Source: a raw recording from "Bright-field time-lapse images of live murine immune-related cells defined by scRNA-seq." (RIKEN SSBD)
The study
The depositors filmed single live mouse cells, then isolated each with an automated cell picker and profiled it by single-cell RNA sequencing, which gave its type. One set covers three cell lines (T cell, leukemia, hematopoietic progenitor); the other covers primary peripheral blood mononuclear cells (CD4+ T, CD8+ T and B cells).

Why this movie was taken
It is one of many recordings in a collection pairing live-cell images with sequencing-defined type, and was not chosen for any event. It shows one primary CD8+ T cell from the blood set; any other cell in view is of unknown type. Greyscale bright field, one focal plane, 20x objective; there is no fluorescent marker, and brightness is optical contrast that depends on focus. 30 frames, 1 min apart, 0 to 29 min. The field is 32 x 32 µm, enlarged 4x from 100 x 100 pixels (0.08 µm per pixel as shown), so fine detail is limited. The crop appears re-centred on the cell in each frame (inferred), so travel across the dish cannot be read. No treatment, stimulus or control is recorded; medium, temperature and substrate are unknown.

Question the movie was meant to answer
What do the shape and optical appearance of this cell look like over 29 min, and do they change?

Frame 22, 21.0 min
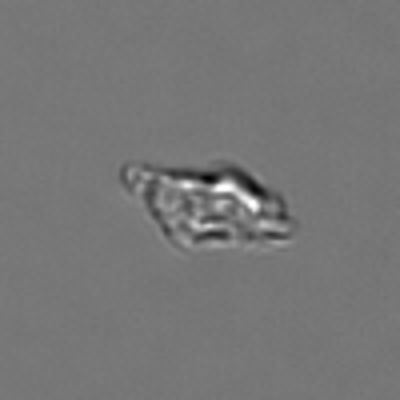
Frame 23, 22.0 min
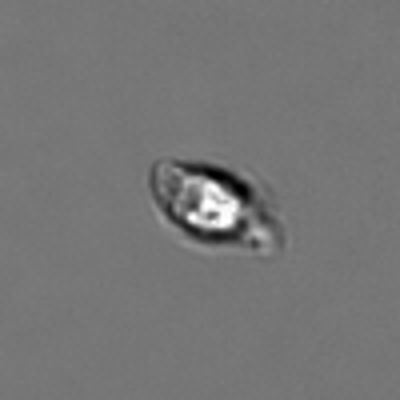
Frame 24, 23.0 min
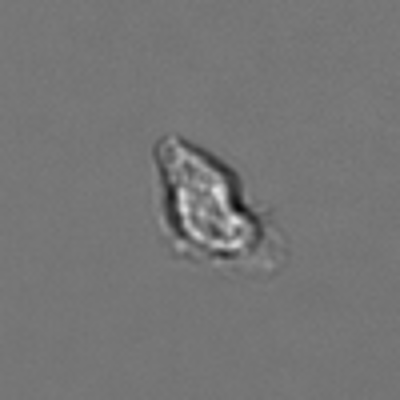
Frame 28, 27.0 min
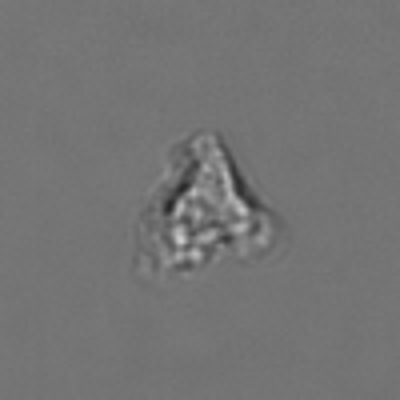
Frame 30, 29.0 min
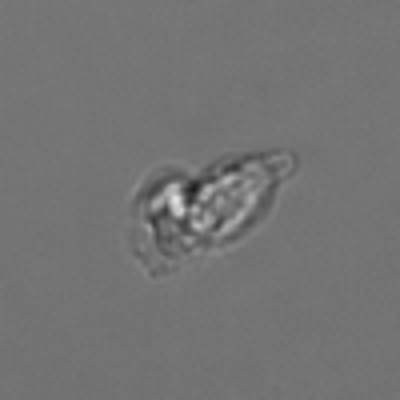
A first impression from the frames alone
The cell rounds up and nearly stops, then re-polarises within about 1-2 min and resumes travel. Seen: the pointed tail and side arm of 24 min no longer stand out at 25 min, and the body is near-round at 25-26 min. A single smooth lobe then appears, followed by a wide ruffled edge at 27 min and a new fringed front with an opposite knob by 29 min. From the earlier notes, displacement falls to about 3 and then 1 µm/min and returns to 9, 14 and 15 µm/min. This works as an internal control: a steady current strong enough to account for most of the 14 µm/min average should also have moved the rounded cell, unless it was then firmly attached. Inference: most of the travel needs a polarised shape. The cell can rebuild polarity quickly with no recorded stimulus, either through noise or through a residual front-rear cue that survives rounding. The path over the record stays nearly straight despite this loss of shape, so directional memory or an outside cue deserves a test.

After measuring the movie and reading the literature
A crawling T cell rounds, pauses, then restarts
In one of one recorded episodes, a mouse CD8+ T cell moving at about 14 µm per minute partly rounded up, almost stopped for two minutes and then moved off again, an ordinary kind of pause that gives no evidence of a memory for direction.

Two tests that the interpretation needs cannot be run: no neighbour is in view during the pause, and one episode cannot test directional memory. A third, whether displacement needs a polarised shape, came out against a general rule: in the five opened movies 43 of 97 round frames moved more than 3 µm/min.

The event itself is real. The crop follows the cell, but the background texture belongs to the camera and recurs in other plates' movies. Single frames of this movie placed on those mosaics land within 1 px of the chained track. The cell averages 13.9 µm/min, falls to 2.6 and 0.8 µm/min between 24 and 26 min, and returns through 8.5 to 13.6 and 15.7; these are the two slowest of 29 steps. At 25 min it has the roundest outline of 30 frames, although a cap and a spike remain. Images are single-plane crops, enlarged and not averaged. Re-centring hid the motion but did not create the stop; one-minute sampling could hide brief excursions.

The cell seems to propel itself. At 7-9 min a round neighbour moved 6.2 and 7.8 µm/min; subtracting it leaves 13.0 and 14.4 µm/min for the T cell, at a different heading. Heading also follows body axis modestly (circular-shift p 0.03-0.10). A drift lapse alone would therefore not explain the stop. Yet the first reader's control is only partial: unpolarised cells do travel here, and six of six moving cells, one from a folder I did not open, share a quadrant in the camera frame. A fixed cell on plate 2 argues against stage drift. Flow or another shared bias is inferred, not shown.

Against a tight shape-speed link: without the pause the correlation is weak (rho 0.26, p 0.19), circularity shows none, and a compact triangular cell at 20 min was moving fast. No other opened movie repeats the episode, 0 of 5.

Memory is not supported. The turn across the pause is 63-70° with 3-step means but ordinary with shorter windows. Straightness, 0.90, is matched by plate7_38, a mostly round cell, at 0.91. The lobe at 26 min pointed near the old heading, one observation.

I commit to a spontaneous pause of a self-propelled T cell, about 70%; its trigger and attachment are untested. The nearest opened paper, PMC5747518, already describes spontaneous, calcium-linked pauses in isolated T cells and cites rounding and polarity loss. What remains new is one mouse CD8+ case in bright field. The record does not mention it, and no source paper was found.

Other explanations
1. Lull in a passive current with coincidental rounding, about 12%. For: six of six moving cells share a quadrant in the camera frame (R 0.95, p 0.0004; five without other8, R 0.97, p 0.0008); round drifting cells have lulls (consecutive steps under 3 µm/min: plate7_38 2 of 28, plate6_10 7 of 28). Against: 13-14 µm/min remains after subtracting the neighbour. That subtraction is imperfect, since a cell at another height or attachment feels a different flow.
2. Adhesion or snagging came first and rounding followed, about 12%. Not separable here.
3. Stage drift, about 4%. plate2_10's cell moves 0.5 µm per step or less; drift in the main movie is bounded only at 24-26 min.
4. Registration or focus artefact, about 2% for the stop. Focus change may exaggerate roundness.
5. Directional memory: no support. One episode cannot test it, the turn is window-dependent, and straightness 0.90 is matched by plate7_38 (mostly round, 0.91) and plate2_13 (round in 12 of 30 frames, 0.95).
6. "Most travel needs a polarised shape" as a rule: not supported as net displacement. In the 5 opened movies 43 of 97 round frames (43 of 67 without the fixed cell) moved over 3 µm/min. Passive movement may explain these, so a rule for active crawling is untested.

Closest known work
Nearest: PMC5747518 (opened, passages). Isolated human T cells in microchannels pause spontaneously without cell contact, in step with Orai1 Ca2+ signals; it cites earlier work for Ca2+-linked arrest, loss of polarity and rounding. Same: spontaneous pause, speed under 2 µm/min counted as arrest. Differs: confinement, cell source, calcium measured. What is left as new is only one mouse blood CD8+ T cell in bright field, unconfined as far as recorded.
PMC10562802 (opened, passages): human naive CD4 T cells on ICAM-1 with CCL21 alternate between adherent crawling at 14.2 µm/min and slower non-adherent motion at 6.2 µm/min; it warns that residual drift washes away weakly adhesive cells. Same: speed range and drift caution. Differs: chemokine, measured adhesion.
PMC4328143 (opened, passages): contractility fluctuations trigger polarised fast motility in zebrafish progenitors; a candidate mechanism only.
PMC7237209 (abstract only): T cell speed coupled to persistence. PMC10651737, PMC6527389 (abstracts only): T cell direction under flow depends on the surface.

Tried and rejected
An unusual turn across the pause: rank 1 with 3-step windows, but 5-14 with shorter windows at a 2-step gap, so dropped as a claim. Aspect ratio alone as roundness: flags triangular cells (20, 27 min). Speed against circularity in this movie: none (rho -0.01). Faint spots at 24-26 min as debris tracers: background texture by eye, no flow test. The step from 10 to 11 min: weak pairwise match (z 9.9 against 8.8), endpoints confirmed on another plate's mosaic (frame indices 10 and 11). Viewing other8 failed. Not possible here: neighbours at 24-26 min, beads, adhesion or calcium readout, many-cell heading test.

